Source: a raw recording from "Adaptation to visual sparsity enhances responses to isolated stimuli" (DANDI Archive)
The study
The authors image genetically targeted neurons of the motion-vision pathways in the optic lobe of living, head-fixed Drosophila by two-photon microscopy while the fly views light and dark patterns. They ask how these neurons adapt to stimulus sparsity, that is, whether contrast changes are rare and isolated or dense.

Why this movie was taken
It is one of many recordings across cell types of the ON (brightening) and OFF (darkening) pathways; nobody chose it for what it shows, and it may be uneventful. L1 lamina neurons, an input to the ON pathway, express GCaMP6f (brighter = more calcium) in a 2-7-day-old female (UASGC6f_L1(5a)). Top: fluorescence in one optic-lobe plane. Bottom: difference from each pixel's median in the clip (grey none, white brighter, black dimmer), smoothed more. The clip is one minute, starting 5.3 min into a 15-min recording; 4 raw frames are averaged per frame, about 0.31 s apart at the stated 13 frames/s (the file also carries a conflicting rate of 3). Stimuli and their times are not recorded; the scale is unknown. Speckle is photon noise, paired black and white edges may be tissue motion, and faint stripes stray stimulus light. Bleaching was not corrected. No structures are labelled.

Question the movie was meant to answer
Does calcium in L1 neurons change during visual stimulation, and if so when, where and in which direction?

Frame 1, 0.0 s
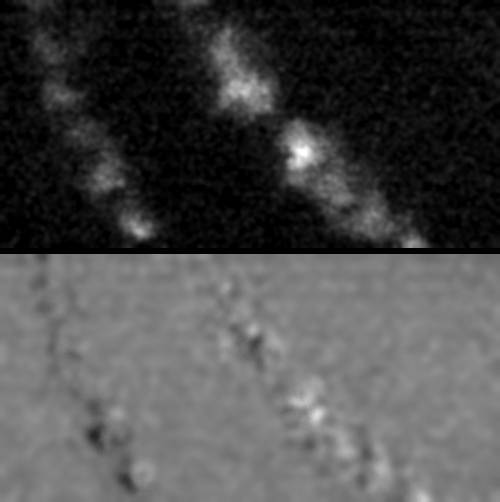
L1 neurons, one per visual column, carry photoreceptor signals from the lamina into the medulla. From other work, light makes photoreceptors R1-R6 release histamine, which opens chloride channels and hyperpolarizes L1; darkening relieves this inhibition, so L1 depolarizes and calcium enters its terminals. L1 releases glutamate, which inhibits Mi1 and Tm3 through GluClα chloride channels, although GABA receptors also contribute to their ON responses (PMC6845231). This sign inversion helps a cell excited by darkness feed the ON pathway. GCaMP6f should therefore brighten to darkening and dim to brightening, and the experiment asks how such responses depend on how sparse the contrast changes are.

Here L1 arbors form two parallel rows of patches, probably the terminals in medulla layers M1 and M5 cut across neighbouring columns; which row is which cannot be told. All the larger patches already glow, so the terminals hold some resting calcium, but uneven brightness may equally reflect indicator expression or how the plane cuts each arbor.

No coordinated calcium rise is evident. The dimmer row averages about 14% below its median, with dark patches outweighing bright edges, so a slight displacement of the tissue is not the whole story. The other row averages about 3% above its median, which could be calcium, motion or less bleaching this early; one frame cannot decide.

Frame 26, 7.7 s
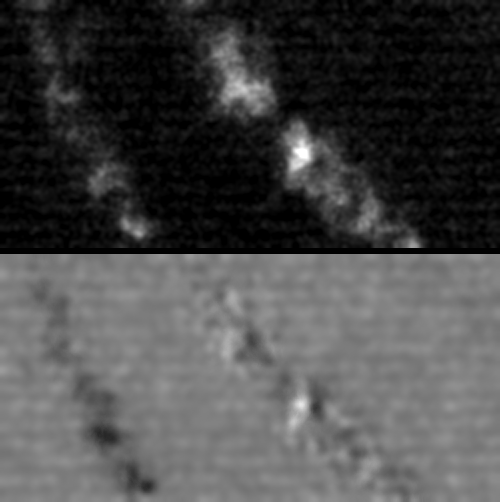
The L1 terminals of the dimmer row spend most of these eight seconds at a low signal, probably low calcium, with brief interruptions. The row is typically 13-31% below its median, comes back near it at 3.7, 4.3 and 5.8-6.2 s, and for a single averaged frame at 4.6 s rises about 27% above it, all visible terminals together, before falling back by 4.9 s. Bleaching would make early frames brighter, not dimmer.

The brain of the head-fixed fly is also moving: gain and loss on the brightest terminal of the other row swap flanks in nearly every averaged frame. From 6.5 to 7.7 s the dimmer row stays low in both positions, so sideways motion does not set its level. The brighter row lies only about 2% below its median on average, so if both rows are arbors of the same L1 cells, the change is much weaker there.

Light holding L1 hyperpolarized would give this low level, and the 4.6 s rise would fit a brief darkening. But terminals that are simply not responding could look the same, and a shift of the dimmer row in depth is not excluded.

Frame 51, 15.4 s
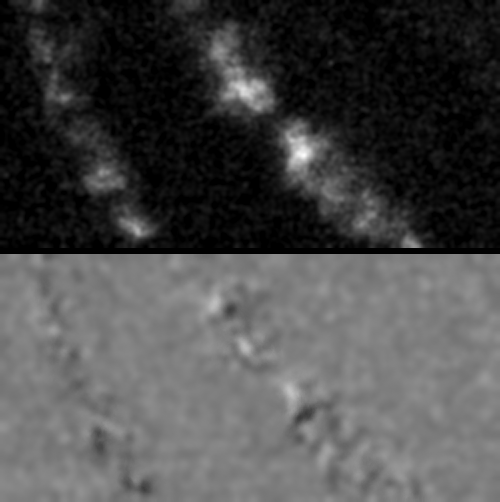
The L1 terminals of the dimmer row leave their low level and probably go through two brief shared rises in calcium. The row stays about 20-25% below its median until 9.5 s, reaches it at 9.8 s and stands about 19% above it at 10.2 s. It remains slightly raised to 11.1 s, peaks again at about 27% at 11.7 s, and is 17% below its median by 12.3 s, after which it flickers close to the median. Neighbouring terminals change together, with almost no dark edges beside them at the two peaks.

In the brighter row, the paired edges on the brightest terminal flip sides between 7.7 and 8.9 s, and again between 10.2 and 11.7 s, yet the dimmer row stays low through the first reversal and is high on both sides of the second. Sideways motion therefore explains it poorly, although movement in depth remains possible. The brighter row rises too, by about 6% at 10.2 s and 4% at 11.7 s, as expected if both rows are arbors of the same L1 cells with a weaker signal in one.

The direction fits L1 depolarizing as darkening relieves histamine inhibition, but stimulus timing is unknown.

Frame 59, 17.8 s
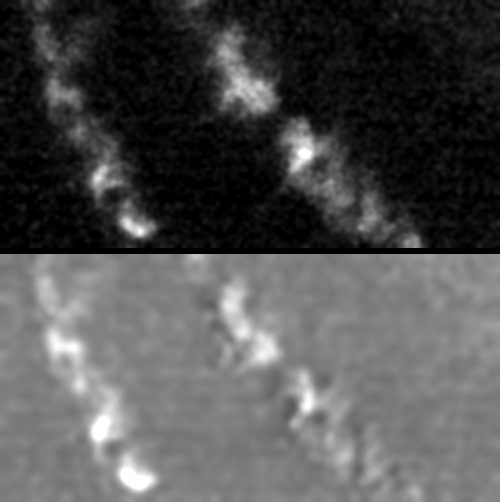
L1 terminals are now probably undergoing a real, shared calcium rise, the clearest so far. From 15.4 to 16.9 s both rows only flicker around their medians. At 17.5 s neighbouring terminals of the dimmer row are slightly raised, and by 17.8 s the whole row is far above its median. Its patches brighten almost in place with little matching loss beside them, and the surrounding tissue stays unchanged, so neither sideways motion nor stray light explains it well.

The near-simultaneous rise across columns suggests a common input, probably darkening over a large area: less histamine would let L1 depolarize and calcium enter its terminals. Stimulus timing is unknown, so this link is a guess.

The brighter row also rises, but less, and with dark edges from motion. This joint change supports the rows being two arbors of the same L1 cells, perhaps differing in calcium entry or resting level. It also makes the weaker rise near 11.7 s more believable as calcium.

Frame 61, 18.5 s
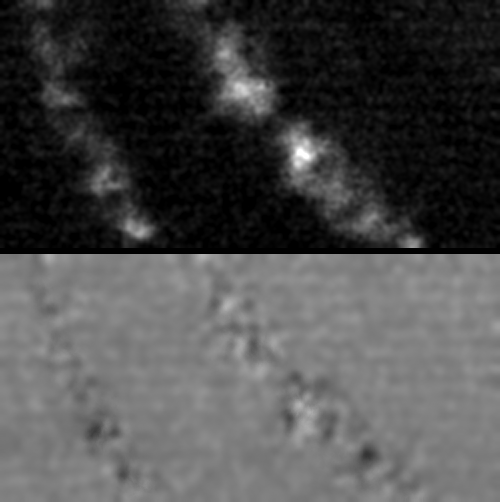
The L1 terminals lose most of their shared calcium rise within one averaged frame. The dimmer row drops from about 52% above its median at 17.8 s to 8% above at 18.2 s and 8% below at 18.5 s. The brighter row falls with it, from about 11% above its median to near it, leaving mixed light and dark spots that look like motion and noise.

If this was calcium, voltage-gated entry probably stopped as histamine hyperpolarized L1 again, while pumps and buffers cleared the terminals. A fall within about 0.3 s looks fast for GCaMP6f, but it does not argue against calcium here: in two other L1 flies of this dataset, the corresponding row rises at the same moment of each recording and falls from about 40% above its median to baseline within one averaged frame. Two separate flies would not move in step, so L1 signals can end this quickly.

At 17.8 s the arbors kept the same pattern of patches as in dimmer frames, which leaves movement in depth as a minor alternative. Brief depolarization is the better reading, though its link to darkening remains a guess.

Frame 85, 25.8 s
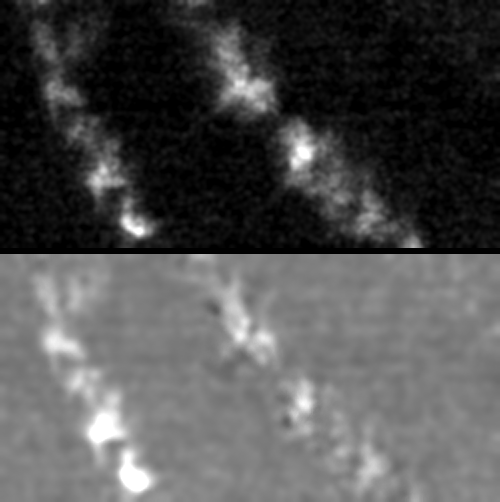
L1 terminals now brighten together again, strongly and in both rows, after several smaller and very short rises. The dimmer row jumps to about 36% above its median for one averaged frame at 18.8 s, with the brighter row up about 7%, and dips to 24% below at 19.7 s. It rises about 23% at 20.6 s and still 16% at 20.9 s, while paired edges in the brighter row show the brain shifting, and reaches about 16% once more at 24.0 s. Otherwise it stays near or up to 15% below its median. By 25.8 s, all its visible terminals stand well above their medians, on average by about 60%, with almost no matching loss, while the background stays flat. The brighter row rises about 12%.

This repeats the 17.8 s pattern at a similar ratio between the rows, which makes a recurring cause more likely than chance. Repeated darkening could relieve histamine inhibition across many columns, depolarizing L1 and letting calcium in, with one set of arbors responding more. A faint side strand near one end of the dimmer row brightens too, by a similar fraction, so it probably belongs to the responding arbors; a small movement in depth is not excluded.

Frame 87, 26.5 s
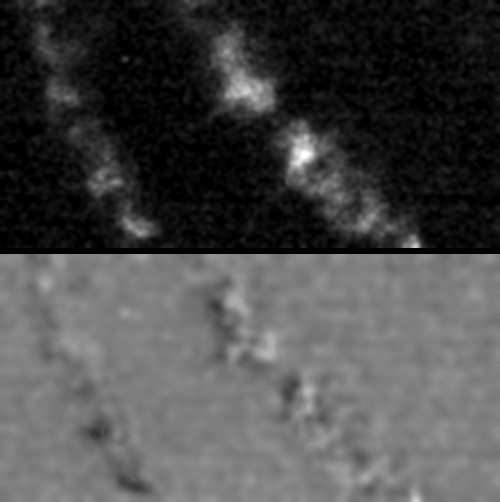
The L1 terminals again lose their shared brightening within one averaged frame. The dimmer row falls from about 60% above its median to 4% above at 26.2 s and 13% below at 26.5 s, while the brighter row goes from about 12% above to 4% above and then 2% below. In the brighter row, gain and loss sit on opposite flanks at 26.2 s and swap sides by 26.5 s, so the brain shifts back and forth as the signal falls.

That motion does not explain the fall, because the dimmer row is near or below its median on both sides of the swing, and both rows drop together in much the same proportion in which they rose. Histamine returning with light could hyperpolarize L1 and stop calcium entry, with pumps and buffers clearing the terminals. The speed resembles the falls seen at matched times in two other L1 flies of this dataset, so it is no evidence against calcium. The slight dip could fit hyperpolarization, but it is no larger than earlier flicker, so I would not call it a response.

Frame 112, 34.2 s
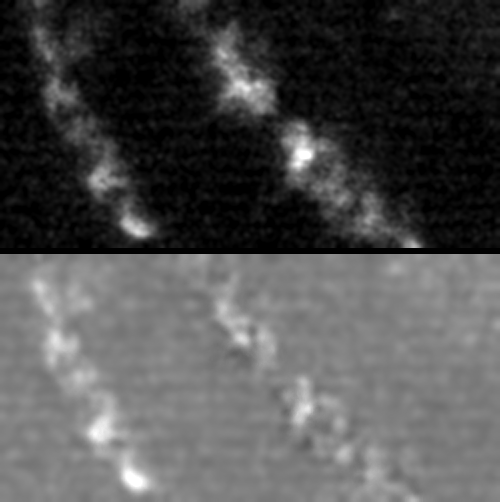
The L1 terminals of the dimmer row swing together between low and raised signal, probably several short calcium rises rather than a quiet stretch. The row is about 33% below its median at 26.8 s, 24% above at 27.4 s, and 32% below at 28.3 s. It then rises about 20% at 30.5 s, 36% at 31.7 s and 22% at 32.3 s, falls 20% below at 32.6 s, recovers by 33.2 s, and is about 38% above at 34.2 s. The brighter row gains clearly only at 34.2 s, by about 6%.

The swing from 31.7 to 32.6 s tells us most. The brain hardly shifts between these frames, yet the dimmer row is high at 31.7 and 32.3 s and low at 32.6 s. Sideways motion therefore cannot be the cause, and calcium is the better reading. At 34.2 s the faint side strand brightens along with the row, as a responding arbor would.

Darkening that lifts histamine inhibition could drive these rises, and returning light the dips between them, but faint stray-light striping is absent at 31.7 s and present at 34.2 s, so it gives no consistent link to the stimulus.

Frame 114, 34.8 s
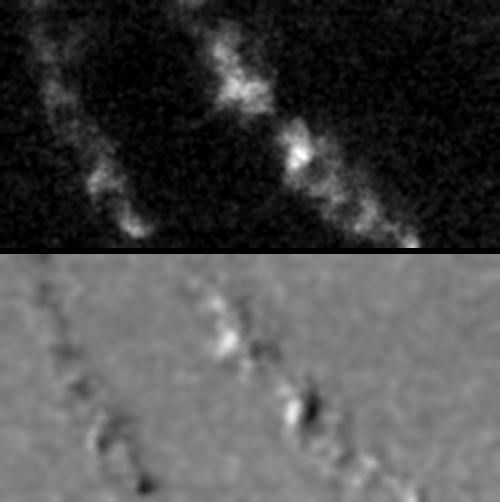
The L1 terminals lose their shared brightening within one averaged frame, as after 17.8 and 25.8 s. The dimmer row goes from about 38% above its median to 8% below at 34.5 s, and is 15% below at 34.8 s. Meanwhile paired edges in the brighter row swap flanks, so sideways motion does not explain why the dimmer row stays low.

The brighter row blurs at 34.5 s but regains its fine texture at 34.8 s without the dimmer row brightening again. Crisp arbors are therefore a poor sign of movement in depth; crispness may only mean less motion during averaging.

If darkening admits calcium, returning histamine would close the channels and let pumps clear the terminals. Faint stray-light stripes also vanish after 34.2 s, but do not reveal the stimulus polarity. The rises so far come at uneven intervals, from under one second to about seven, so they suggest repeated rather than strictly periodic input. The slight dip resembles earlier flicker.

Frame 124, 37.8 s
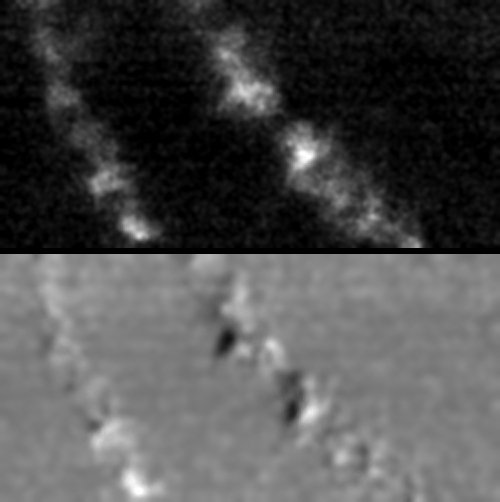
L1 terminals in the dimmer row probably go through two very short shared calcium rises, then begin a third as the clip reaches 37.8 s. A partial rise at 35.4 s, mostly in the terminals at the two ends of the row, becomes a whole-row rise of about 24% above the median at 35.7 s. The row is back at its median at 36.0 s, again about 24% above at 36.3 s, near the median at 36.6-36.9 s, and 17-19% below at 37.2-37.5 s. These are separate peaks, each lasting about one averaged frame, not one long rise.

At 34.8 and 35.4 s the brightest terminal of the other row keeps similar paired edges, yet the dimmer row changes from low to slightly raised, which favours calcium over sideways motion. At 37.8 s those edges have reversed and the middle of the dimmer row gains less than its ends, so motion may shape part of the new rise, which averages about 23%.

Darkening could depolarize L1 each time by removing histamine, but faint stray-light stripes at 35.7 and 36.3 s leave the stimulus polarity unresolved.

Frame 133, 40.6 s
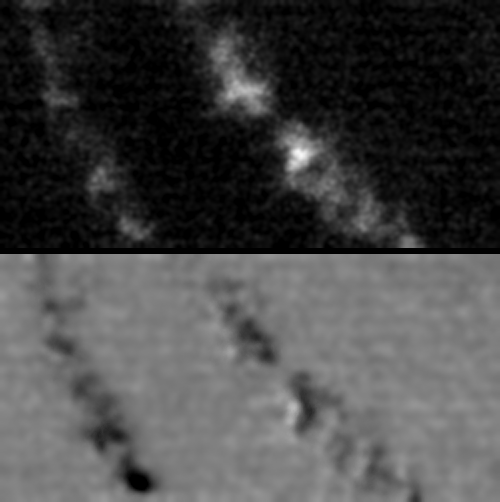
L1 terminals probably go through two shared calcium rises and then the clearest shared decrease so far. The dimmer row falls to its median by 38.2 s and 20% below by 38.5 s, stands about 45% above at 39.4 s, nearly loses that gain at 39.7 s, is about 30% above at 40.0 s, then drops to 28% below at 40.3 s and 40% below at 40.6 s. The brightest terminal of the other row has similar paired edges at 38.2 and 40.0 s, yet the dimmer row is near its median in one case and high in the other, so sideways motion does not explain the rise.

At 40.3 and 40.6 s the brighter row dims too, by about 7 and 10%, with every part of it below its median by 40.6 s. A dip in both rows is what hyperpolarization would give: light-evoked histamine could close calcium channels and lower resting calcium. The speed of the swing is no objection, since L1 in other flies of this dataset falls equally fast, but a movement out of the plane would also dim both rows. Whether the dip lasts should help decide.

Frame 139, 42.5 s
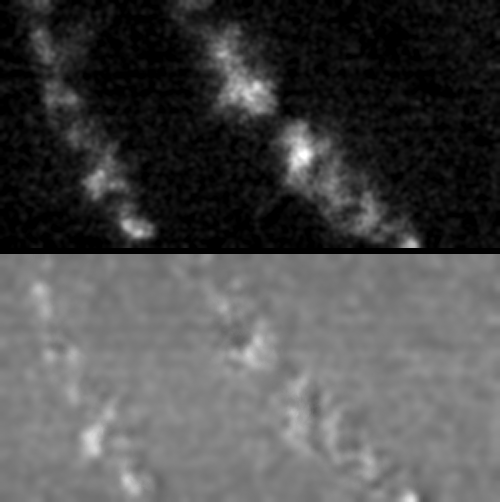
L1 terminals in both rows probably hold less calcium for about two seconds, then rise together. The dimmer row stays 24-33% below its median from 40.9 through 42.2 s, and the brighter row stays below its own by 5-8% until 41.8 s and about 2% at 42.2 s. The small shifts of the brain during this time do not track the level. Lasting histamine inhibition could keep calcium channels closed in both sets of arbors, and the smaller change in the brighter row matches its smaller share of the rises.

The dip needs caution, though. The median includes raised frames, and the dimmer row sat at much the same low level for most of the first nine seconds, so the terminals may simply be at rest, without the extra calcium that their rises add. A steady shift in depth also remains possible.

By 42.5 s the dimmer row is about 16% above its median and the brighter row about 6%, both within one averaged frame, as expected if darkening depolarizes L1. Faint background striping returns, but the gain is concentrated in the arbors.

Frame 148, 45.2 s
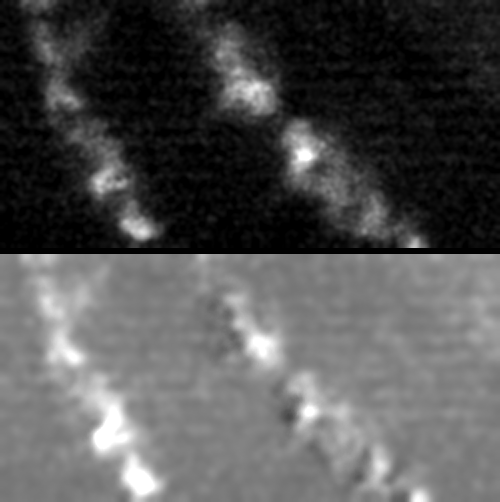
L1 terminals probably finish one clear calcium rise, pass through weaker ones and begin the strongest so far. The dimmer row peaks about 41% above its median at 42.8 s, is 29% and 18% above at 43.1 and 43.4 s, and 7% below at 43.7 s. This stepwise course of about one second is what GCaMP6f would show if calcium entry stopped and the terminals were cleared. The row is briefly 21% above at 44.0 s. After a brain shift at 44.3 s, mainly its end terminals are raised at 44.9 s, but by 45.2 s the whole row is about 70% above its median with almost no matching loss.

The brighter row has similar paired edges at 43.7 and 45.2 s, while the dimmer row is low, then high, so sideways motion cannot explain this rise. Darkening that lifts histamine inhibition and opens calcium channels could, with one set of arbors again responding more: the brighter row gains about 13%. The faint side strand brightens in proportion to the row, as part of the same arbors would. Tissue beyond the brighter row gains a little signal, so stray or out-of-plane light may add slightly.

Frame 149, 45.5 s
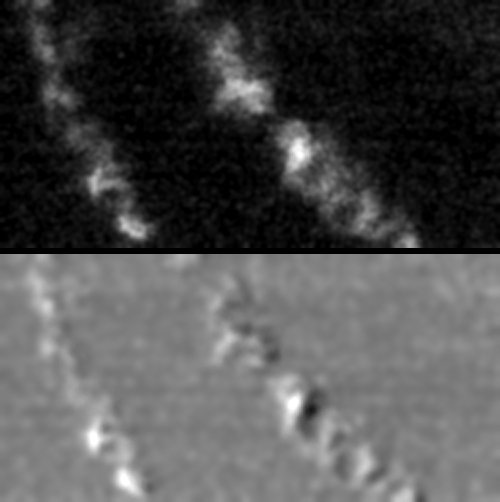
The L1 terminals lose much of their shared brightening in 0.3 s, but this time the dimmer row keeps part of it. The row falls from about 70% to 25% above its median; its terminals at the two ends remain clearly raised and the middle ones faintly so, with only slight loss beside them. After the strong rises at 17.8, 25.8 and 34.2 s, the row was already near its median by this point. A partial fall could mean that calcium entry slowed without stopping, or that the terminals are still being cleared while GCaMP6f holds some calcium.

The brain also moves: gain and loss on the brightest terminal of the other row swap flanks. That row still keeps a small net gain of about 5%, down from 13%, so both rows fall by a similar share. The side strand fades with the row, as it should if it belongs to the same arbors. One frame of decay cannot show whether the remaining signal is a decline or a pause.

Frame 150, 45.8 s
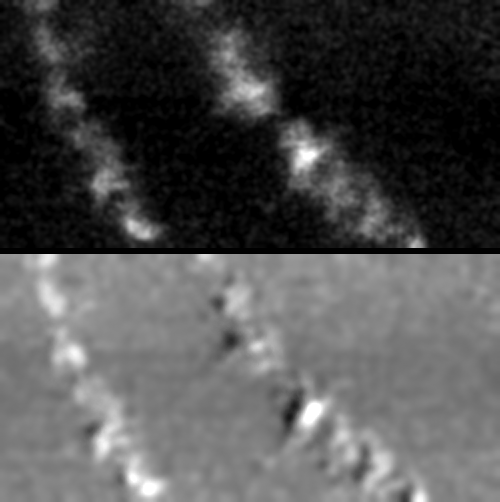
The L1 terminals of the dimmer row probably still hold raised calcium, because the whole row brightens again instead of continuing to fall. Terminals that were only faintly above their medians at 45.5 s are now clearly raised, and the row averages about 42% above its median, with just a small loss beside one terminal. The partial fall at 45.5 s was therefore a brief dip, not the end of the rise.

Gain and loss on the brightest terminal of the other row swap flanks again, so the brain has moved back toward its 45.2 s position. Movement may modulate the signal, but it cannot explain all of it: the dimmer row was low at 43.7 s in a similar sideways position, and has now stayed raised at both extremes.

Continued or renewed darkening could keep histamine low and calcium channels open. The brighter row shows a modest net gain of about 7%, partly masked by motion.

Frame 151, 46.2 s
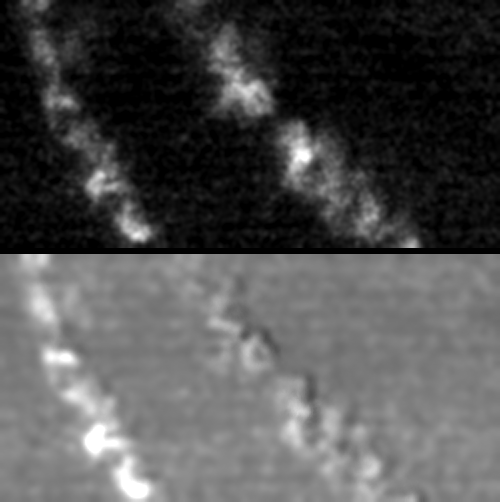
L1 terminals of the dimmer row probably gain still more calcium, and the brighter row rises modestly with them. Every visible terminal of the dimmer row is well above its median, on average by about 60%, with almost no matching loss. The brighter row averages about 9% above, with only thin dark edges, now on the opposite flank from 45.8 s.

The brain has therefore swung back toward its 45.5 s side, where the dimmer row was weaker, yet the row is now stronger. Sideways motion probably did not cause the dip at 45.5 s.

The raised state has lasted about a second, unlike the single-frame peaks at 17.8 and 25.8 s, which suits continued or repeated darkening keeping L1 depolarized. The faint side strand brightens again along with the row, as part of the same arbors would. Background striping returns, so stray light may add slightly, although most of the gain stays within the arbors, and a small movement in depth cannot be excluded.

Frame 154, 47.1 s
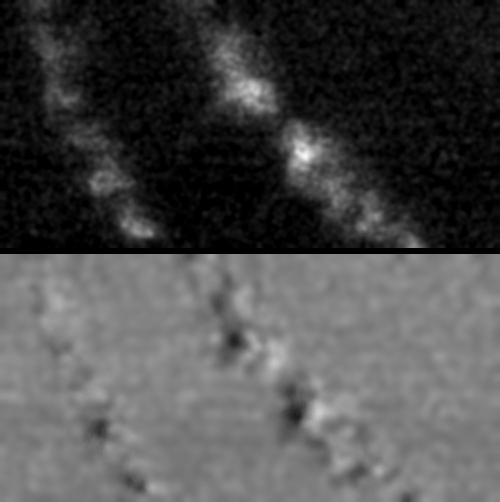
The L1 terminals of the dimmer row now lose their raised calcium step by step, one of the most gradual falls so far. The row is about 44% above its median at 46.5 s, 26% at 46.8 s and near it by 47.1 s, ending almost two seconds of raised signal. Returning light could restore histamine inhibition and close calcium channels, leaving pumps and buffers to clear the terminals while GCaMP6f releases its calcium.

Gain and loss on the brightest terminal of the other row swap flanks in every frame, yet the dimmer row falls steadily. It is also high at 46.5 s but near its median at 47.1 s with similar paired edges, so sideways motion does not explain the decline. The brighter row falls in step, from about 9% above its median at 46.2 s to 5%, 1% and then 3% below. The side strand has lost about half its gain by 46.5 s, a somewhat larger share than the row.

At 47.1 s, two terminals show dark patches with faint gains beside them, which look like displacement rather than hyperpolarization.

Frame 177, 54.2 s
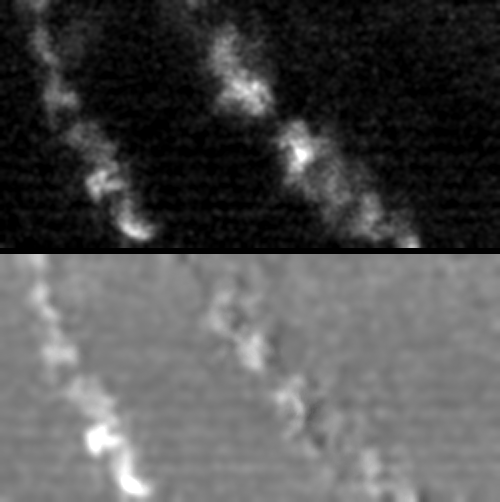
L1 terminals of the dimmer row probably go through brief calcium rises, then a stronger, longer one that is interrupted once. The row is about 25% above its median at 48.3-48.6 s and 18% below at 49.5 s, although the brighter row keeps dark edges on the same flank, so sideways motion does not explain the change. A further rise reaches 24% at 50.2 s. After a lull just below the median around 51.1 s, the row jumps to about 44% above at 51.7 s and stays 16-37% above through 53.2 s, then drops 14% below for one averaged frame at 53.5 s and climbs to about 46% above by 54.2 s.

The brighter row's paired edges swap flanks between 51.7 and 52.9 s while the dimmer row stays high, and they are similar at 52.9 and 53.5 s while the row is high, then low. Both comparisons favour calcium over sideways motion. Closely repeated darkening could depolarize L1 before calcium fully clears, and a brief return of histamine could give the interruption. A slow shift in depth fits the sudden gap poorly.

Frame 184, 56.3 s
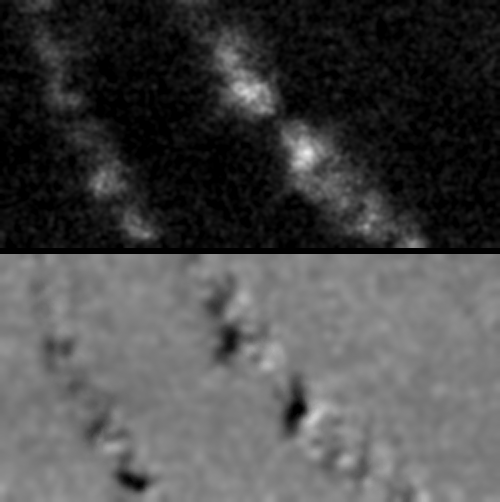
L1 terminals of the dimmer row probably hold raised, fluctuating calcium for another second and a half, then lose it abruptly. The row weakens to about 18% above its median at 54.5 s and 10% at 54.8-55.1 s without reaching it, climbs to 33% at 55.4 s and is about 53% above at 55.7 s. It lies near its median by 56.0 s and 19% below it at 56.3 s. Repeated darkening before calcium fully clears could produce such summed rises, which a slow shift in depth would not.

The brighter row has similar paired edges at 55.7 and 56.3 s, yet the dimmer row goes from very high to low, so sideways motion does not explain the fall. Returning histamine could close calcium channels and let pumps clear the terminals; L1 in other flies of this dataset loses its signal equally fast. The brighter row falls too, from about 7% above its median to 5% below.

Faint thin processes run from the brighter row toward the dimmer row at 55.4 s, possibly L1 axons linking the two layers.

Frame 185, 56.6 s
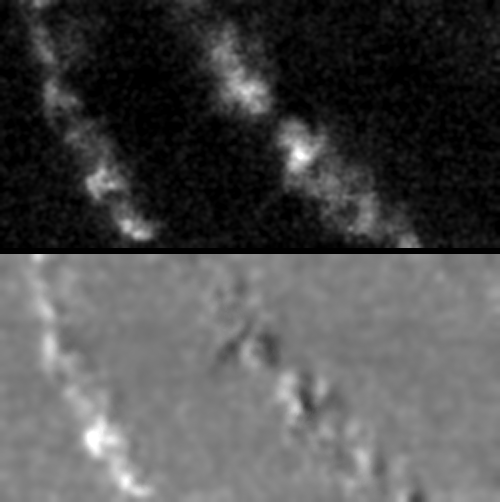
L1 terminals of the dimmer row probably take up calcium again, only about 0.6 s after their signal had fallen to its median. From 19% below the median at 56.3 s, the row is now about 35% above it, with every visible terminal raised, most strongly in two that had shown dark patches, and almost no loss beside them. The fall at 56.3 s was therefore a brief interruption rather than a lasting end to the raised period.

Renewed darkening could lift histamine inhibition and reopen calcium channels, and a rise within 0.3 s is plausible for GCaMP6f. Short gaps like this would follow if light and dark alternate quickly. The brain has also shifted sideways, swapping flanks on the brightest terminal of the other row, so movement may have shaped the dark patches of the dip. The brighter row shows mixed edges and no clear net gain, which is weaker support for calcium than at 45.2 s.

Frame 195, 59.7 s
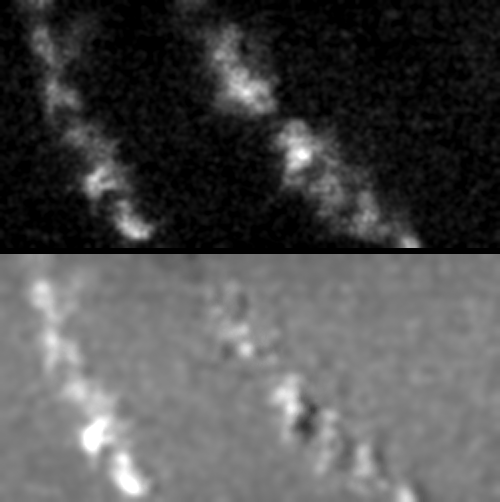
L1 terminals of the dimmer row probably clear their calcium over about a second, then go through three more rises. The row weakens to about 7% above its median by 57.2 s and 10% below at 57.5 s, jumps to 40% above at 57.8 s, weakens and returns to 40% at 58.8 s, nearly loses it at 59.1 s, and is among its brightest at 59.7 s, about 56% above. The brighter row has similar paired edges at 57.5 and 58.8 s, and again at 57.2 and 59.7 s, so sideways motion does not explain these changes. The side strand brightens with the row at 59.7 s, as part of the same arbors would.

Over the minute, L1 calcium probably rises repeatedly and together across columns, strongly in one layer and weakly in the other, and more often in the second half, which bleaching would not produce. Intermittent darkening that relieves histamine inhibition fits, but without stimulus times this remains a guess. The shared low levels, in the first nine seconds and at 40.3-42.2 s, may be light-driven inhibition or simply rest between rises.

